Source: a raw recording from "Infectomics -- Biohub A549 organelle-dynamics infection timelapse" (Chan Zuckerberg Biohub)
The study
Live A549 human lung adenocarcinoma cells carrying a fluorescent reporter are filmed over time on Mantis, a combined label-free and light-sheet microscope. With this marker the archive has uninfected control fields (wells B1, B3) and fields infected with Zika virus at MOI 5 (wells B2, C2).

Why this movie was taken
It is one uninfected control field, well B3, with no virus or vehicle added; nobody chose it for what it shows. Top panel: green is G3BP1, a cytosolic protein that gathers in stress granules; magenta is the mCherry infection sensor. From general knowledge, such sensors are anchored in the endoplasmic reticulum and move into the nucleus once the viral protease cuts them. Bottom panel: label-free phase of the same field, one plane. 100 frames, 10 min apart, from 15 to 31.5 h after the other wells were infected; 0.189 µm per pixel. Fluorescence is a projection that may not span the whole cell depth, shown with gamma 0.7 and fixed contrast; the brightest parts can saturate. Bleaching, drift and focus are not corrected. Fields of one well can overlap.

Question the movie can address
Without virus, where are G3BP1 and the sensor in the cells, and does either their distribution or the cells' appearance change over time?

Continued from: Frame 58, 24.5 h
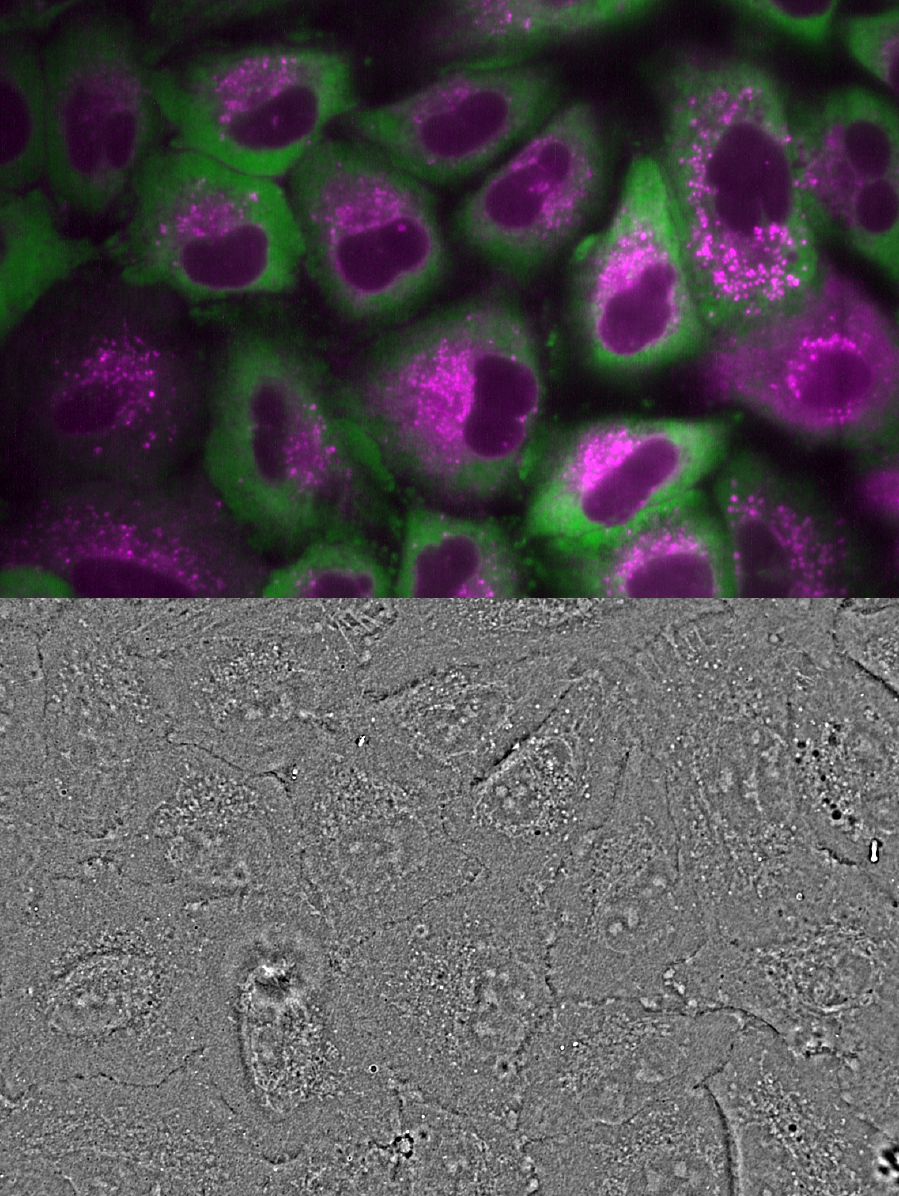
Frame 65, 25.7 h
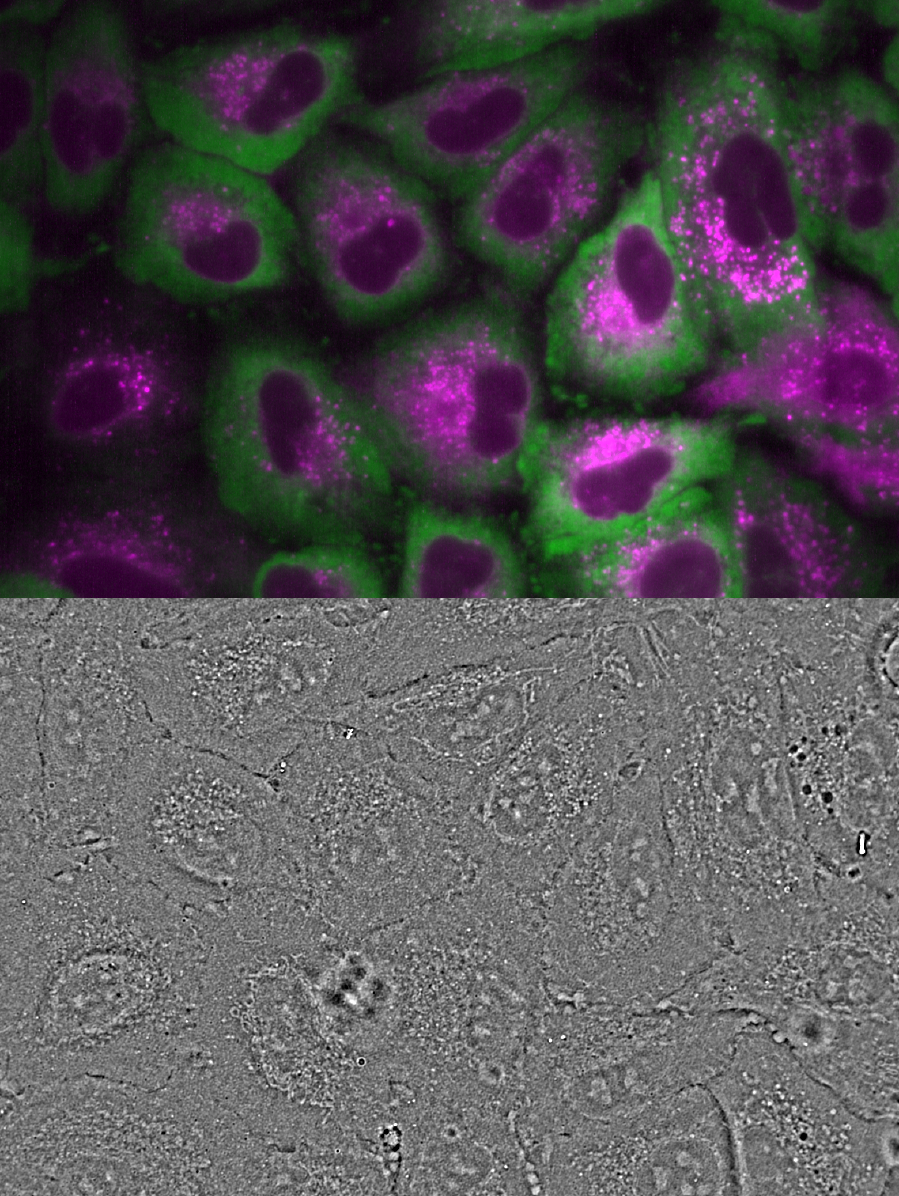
The upper daughter of the first pair is repolarising. Its nucleus rotates and shifts about 5 µm toward the narrow apex, while the sensor puncta move from that side to the side facing its sister. The cell's base broadens toward the sister gap over the same interval. In other migrating cells, nuclear displacement can leave the centrosome and its vesicles ahead of the nucleus. That may be happening here, though no centrosome is labelled. My earlier view that nucleus and puncta reorient together fails here, since they exchange positions. The rounded nuclear lobe at 24.7–24.8 h blends into a smoother oval by 25.3 h, suggesting reversible deformation.

The lower daughter turns its nucleus less and keeps its cluster toward its sister, so both clusters now face the gap. The sensor-rich cell narrows its protrusion into that gap, and the second sensor-rich region spreads farther inward from the edge, possibly its sister.

The central clump wobbles back and forth, up to about 11 µm in ten minutes and 15 µm in net, while the cells beneath stay spread, again favouring debris. No stress granules or sensor-filled nuclei are evident.

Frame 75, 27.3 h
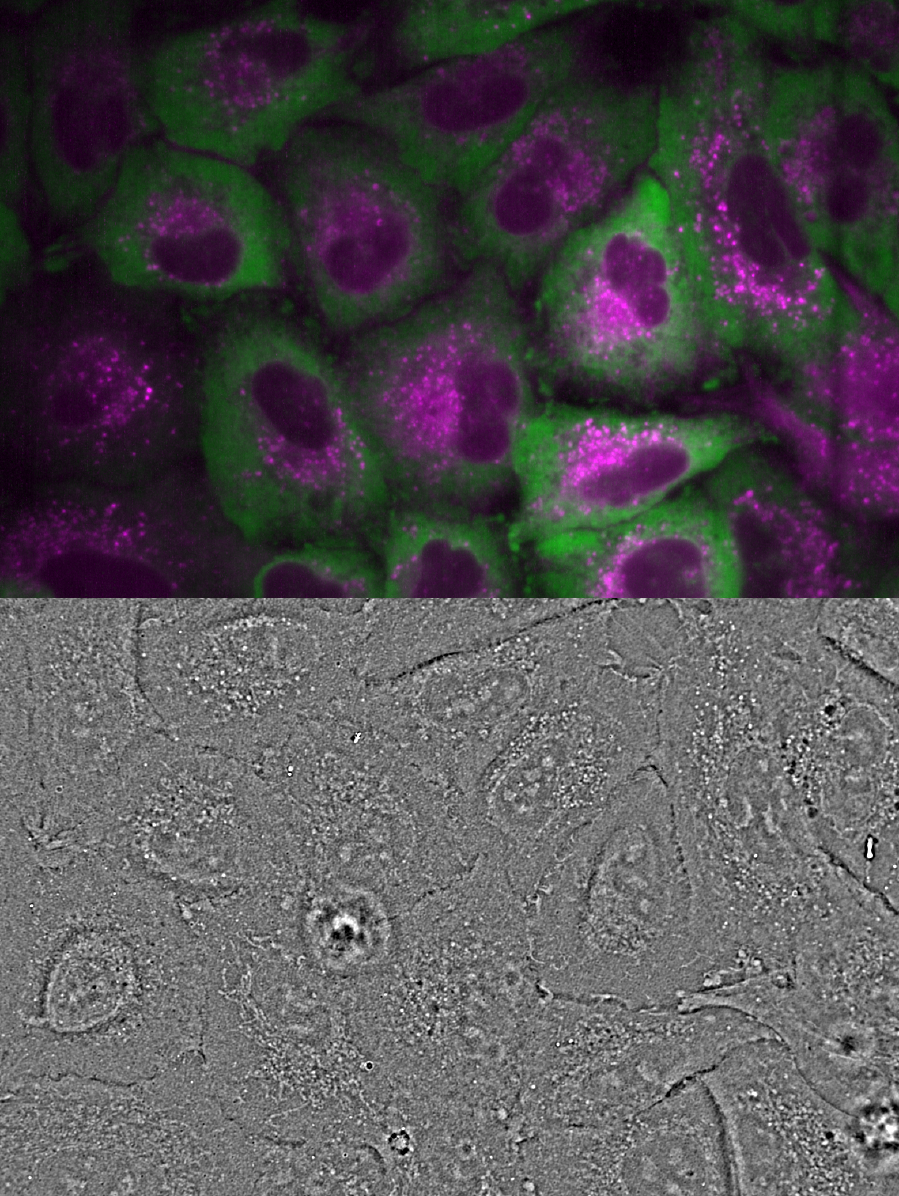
The upper daughter of the first pair folds its nucleus again while its cytoplasm stays organised. The nucleus is a smooth oval until about 26.5 h, gains a notch by 26.8 h and is clearly lobed by 27.3 h, with sensor puncta packed against the indented side. Microtubule-driven crowding by centrosomal organelles may be pushing the envelope in, since lobing and cluster face each other, but intrinsic nuclear softness would also fit. The lower daughter draws out into a taper toward the sensor-rich cell.

That cell withdraws most of its protrusion from the sister gap, mainly after 27.0 h. A thin sensor streak and a pointed tail in phase remain, either its own or from the second sensor-rich cell below it. Its nucleus is no longer resolved, so sensor entry cannot be judged.

A corner neighbour bulges into view as a smooth, steep-sided dome by 25.8 h, turns angular from 26.5 h and broadens, yet keeps a steep border at 27.3 h. Mitosis is possible, but no retraction fibres, furrow or sister are visible. G3BP1 stays diffuse; hazier nuclei on the far side probably reflect sampling level.

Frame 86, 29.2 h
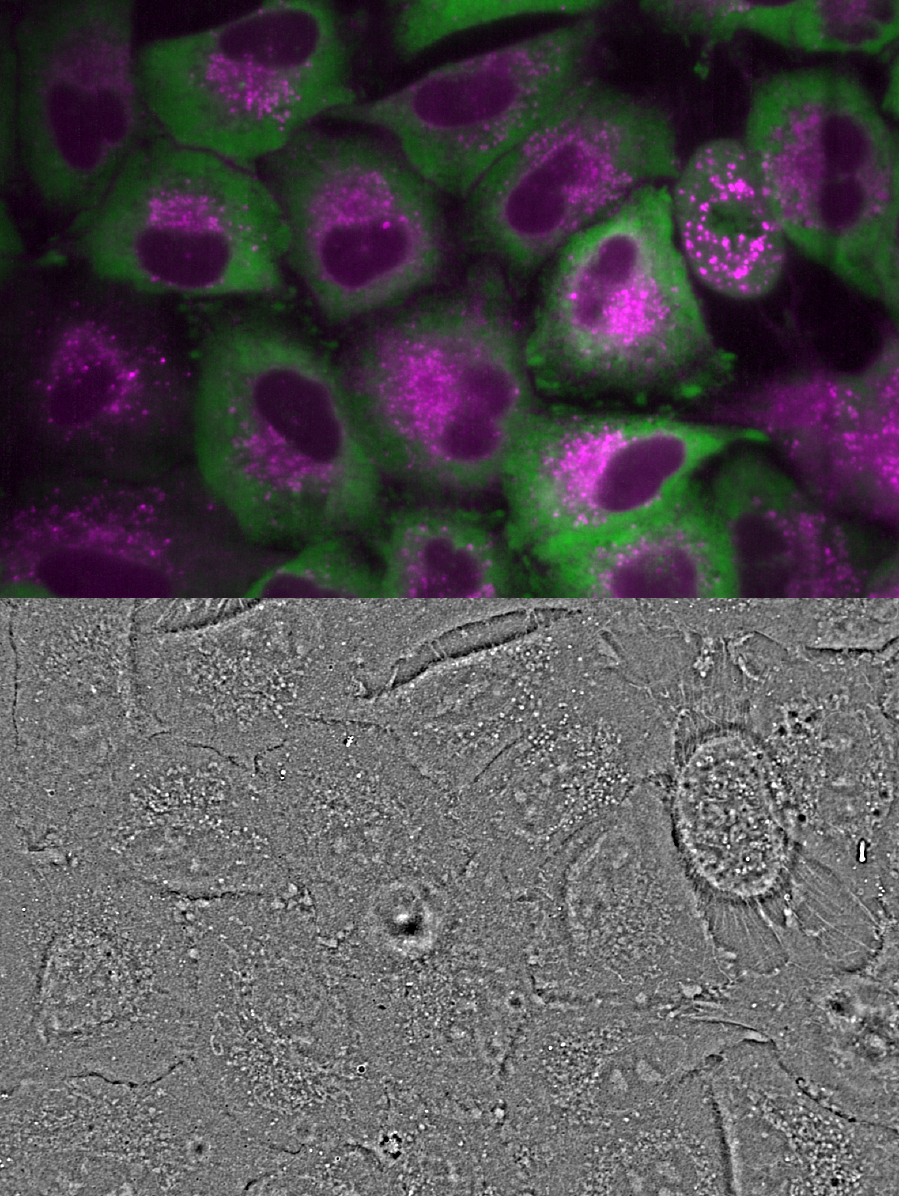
The large, puncta-rich cell beside the first upper daughter has entered mitosis. It stays spread, with a sharply dark nucleus, through 28.8 h. At 29.0 h, while still elongated, it draws in its margins and G3BP1 floods the nuclear area, rising from about a fifth of the cytoplasmic signal to over half. By 29.2 h it is an oval about 20 by 30 µm. The envelope has therefore probably opened before rounding was complete. Phase shows fans of retraction fibres across the footprint it vacated, consistent with adhesion release and cortical contraction. Around a small dark zone, probably condensed chromosomes, discrete sensor puncta form a ring, as if the spindle keeps vesicles out. The puncta stay separate through rounding, which favours vesicles over continuous ER. Division is not yet visible.

The upper daughter's nucleus smooths by 28.0–28.3 h while its puncta remain packed alongside, then narrows and indents again. Crowding by organelles alone therefore explains the lobing less well than I suggested; changing forces on a soft nucleus fit better. Sensor haze now crosses the nucleus's lower part, probably from overlying vesicles or ER. No stress granules or clear nuclear filling appear.

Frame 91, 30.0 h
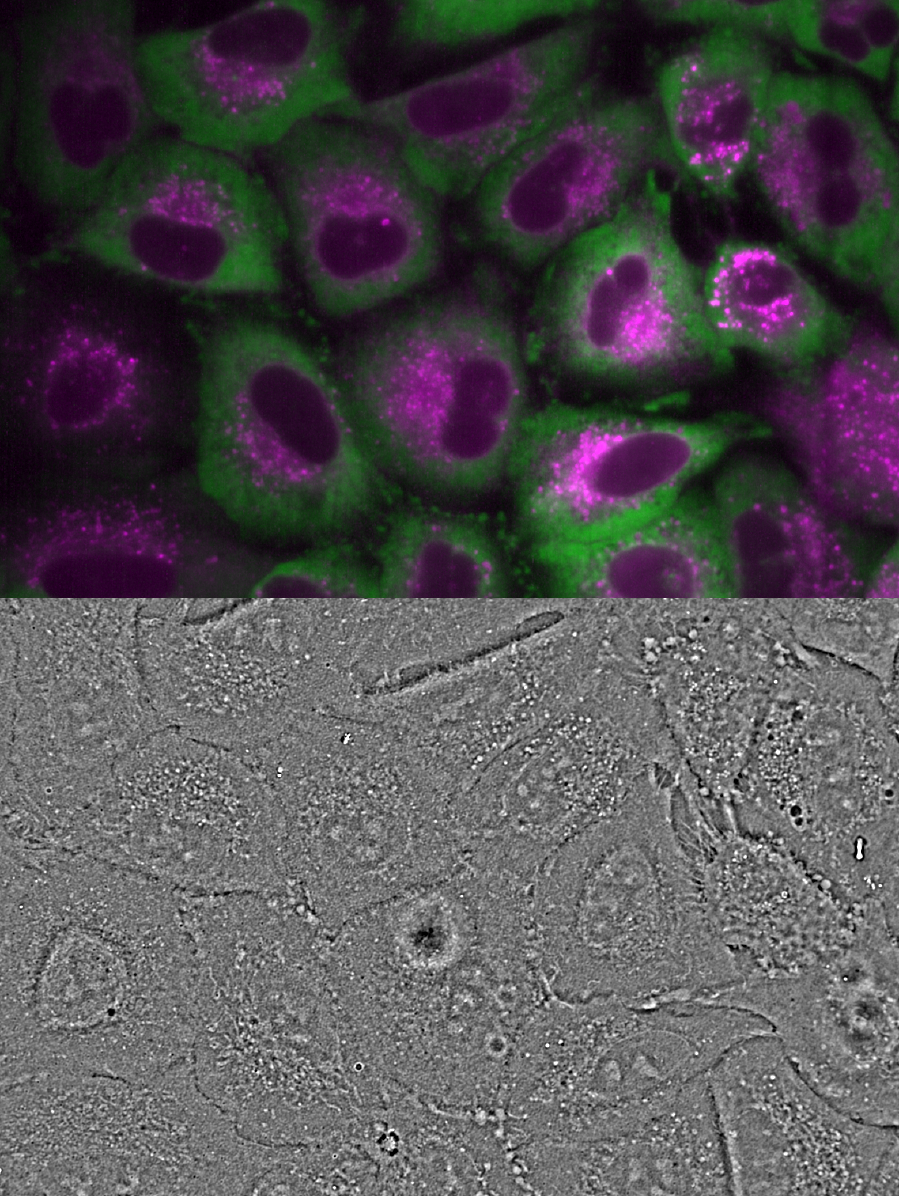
The puncta-rich cell has divided, confirming the mitosis suspected at 29.2 h. It contracts to roughly 18 by 21 µm by 29.3 h, and by 29.7 h two daughters lie along its long axis, with rough borders and still touching. They respread over the old footprint by 30.0 h. Each has a small nucleus that again excludes G3BP1, probably because its envelope has resealed.

Both daughters inherit many sensor puncta, so the vesicles were shared. Here the puncta wrap much of each nucleus and are dense on the sister-facing side, whereas earlier pairs packed them on the far side. Clustering at former spindle poles is therefore not a general rule after division. Vesicles may have stayed near the midzone or moved quickly as nuclei or centrosomes repositioned.

The first upper daughter's nucleus is clear again, with two lobes, so its haze was probably overlying vesicles or ER. No stress granules or sensor-filled nuclei are evident, though the edge sensor-rich cell's nucleus remains unresolved.

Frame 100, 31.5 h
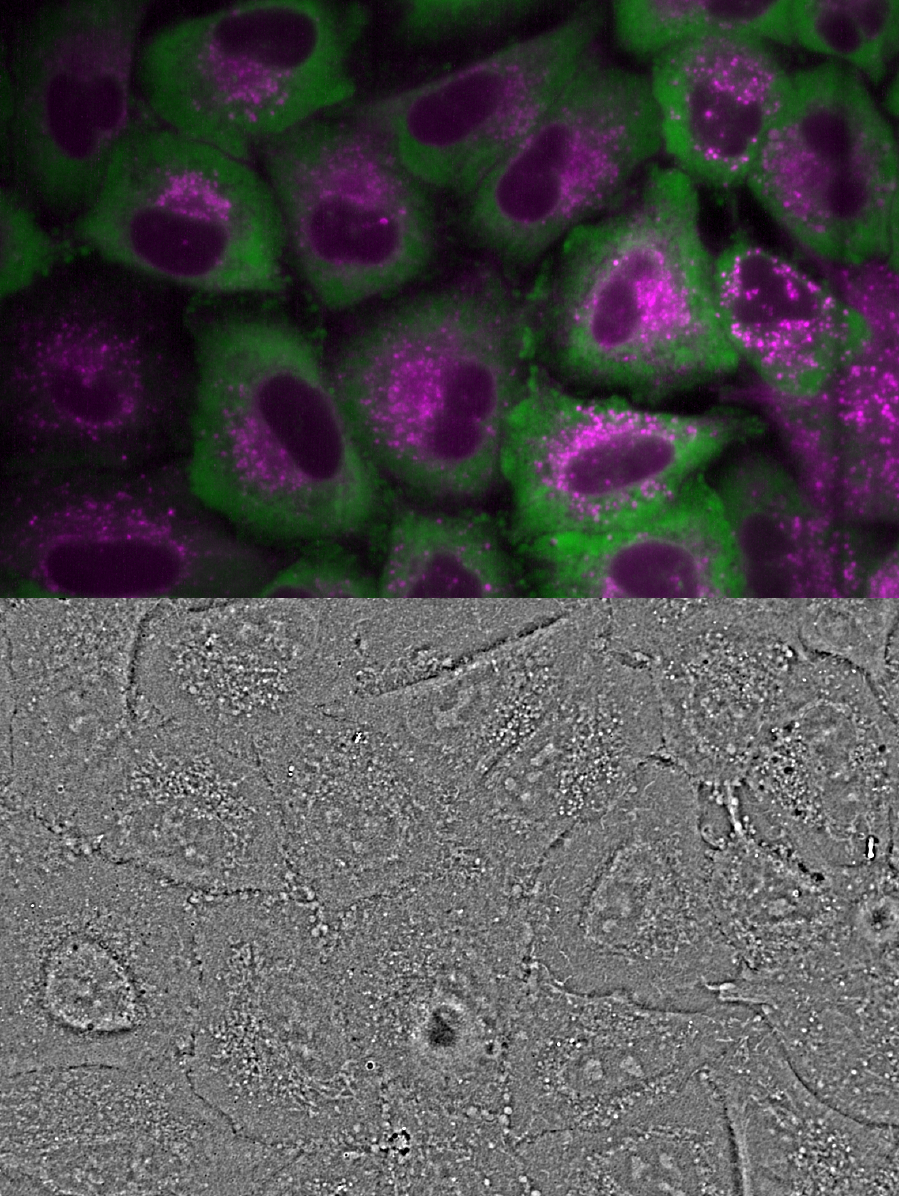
The latest pair of daughters is re-entering interphase. Both spread back into the sheet while their nuclei enlarge, the lower one's from roughly 9 to 13 µm across, consistent with protein import and chromatin decondensation. Sensor puncta first ring the lower nucleus, then from about 31.0 h many lie on the side away from the sister; the upper daughter's cluster shifts outward too. My 30.0 h note therefore judged too early: far-side clustering may simply have been delayed here, perhaps until microtubules regrew. Bright spots over the lower nucleus probably overlie it, since the rest stays dark.

In the first lower daughter, the one-sided cluster loosens around the nucleus, so vesicle position remains dynamic long after division.

Over 16.5 h, repeated division and migration moved puncta and reshaped nuclei, but produced no visible stress granules or clear nuclear filling. Small granules and the edge sensor-rich cell's unresolved nucleus remain blind spots. Apart from one border cell that probably died near 15.8 h, the sheet stays spread and dividing to the end, making location relative to a resolved nucleus the useful infection criterion.

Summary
These A549 cells form a living, proliferating sheet, in which adhesion, actomyosin, microtubules and the nuclear envelope probably organise the reporters. From 15.2 h, G3BP1 is diffuse in the cytoplasm and excluded from interphase nuclei. The sensor is mostly bright perinuclear puncta over a weaker, probably ER, haze. At 15.2–17.3 h cells crawl and remodel their margins. One border cell blebs and collapses at 15.8 h, probably by apoptosis, leaving a dark-grained clump, and neighbours spread into its place. Complete divisions follow at 18.5–19.0, 20.3–20.8, 22.7–23.5 and 29.0–30.0 h, with others at the field edges; the elongated, sensor-rich cell probably divides out of view near 22.3–22.8 h and returns as two sensor-rich cells. Each dividing cell rounds, usually with retraction fibres still attached. Where the centre is clear, G3BP1 enters it, as expected when the envelope opens, while sensor puncta stay around it. At 29.0 h this entry precedes full rounding. The daughters respread, exclude G3BP1 from their nuclei again and inherit the puncta. In between, nuclei lobe, rotate and smooth, and puncta change sides. By 31.5 h the cells look smaller and more crowded, probably because divisions added cells, yet they remain spread. The other dark-grained clumps are probably remains of earlier deaths.

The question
Partly answered. Without virus, G3BP1 is cytosolic and the sensor perinuclear, largely punctate. Neither changes state lastingly: 18.5, 22.0, 24.5 and 31.5 h show diffuse G3BP1 and, outside mitosis, dark resolved nuclei. Mitosis mixes G3BP1 into the nuclear space briefly (18.5–18.8 and 29.0–29.5 h), and daughters restore the boundary within about 10–50 minutes. The cells' appearance changes through migration, division and crowding, with one probable death in view.

Small granules could be missed, especially in blur at 15.0 h and lost margins at 24.3 h. One edge cell's nucleus stays unresolved late. This uninfected field cannot itself show that the sensor responds to virus. An infected field of the same plate, compared by eye, has many sensor-filled nuclei and bright G3BP1 dots, neither seen here.

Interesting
1. The sensor puncta may be lysosomes holding mCherry that outlasts the rest of the sensor; mCherry's fluorescence persists in lysosomes and it can be cut free from fusion partners there (PMC3931630). They stay discrete through rounding at 29.2 h, and phase granules lie beside some clusters at 31.5 h. Confidence is moderate; aggregates or Golgi vesicles are possible. LAMP1 co-staining, bafilomycin and an uncleavable sensor would test this.

2. Puncta often gather on the side of the nucleus away from the sister after division (19.5, 20.8 h), later in the last pair (31.0 h), then switch sides. They may follow the centrosome through dynein. The movement is certain, the cause a guess. Centrosome imaging with dynein inhibition or nocodazole would test it.

3. One cell keeps two rounded G3BP1-free profiles beside phase-dark droplets (18.5–24.5 h, less clear at 31.5 h). It may be binucleate, perhaps from failed cytokinesis, with lipid droplets or vacuoles. Confidence is low, since deep lobes would look alike. DNA and lamin z-stacks with BODIPY would decide.

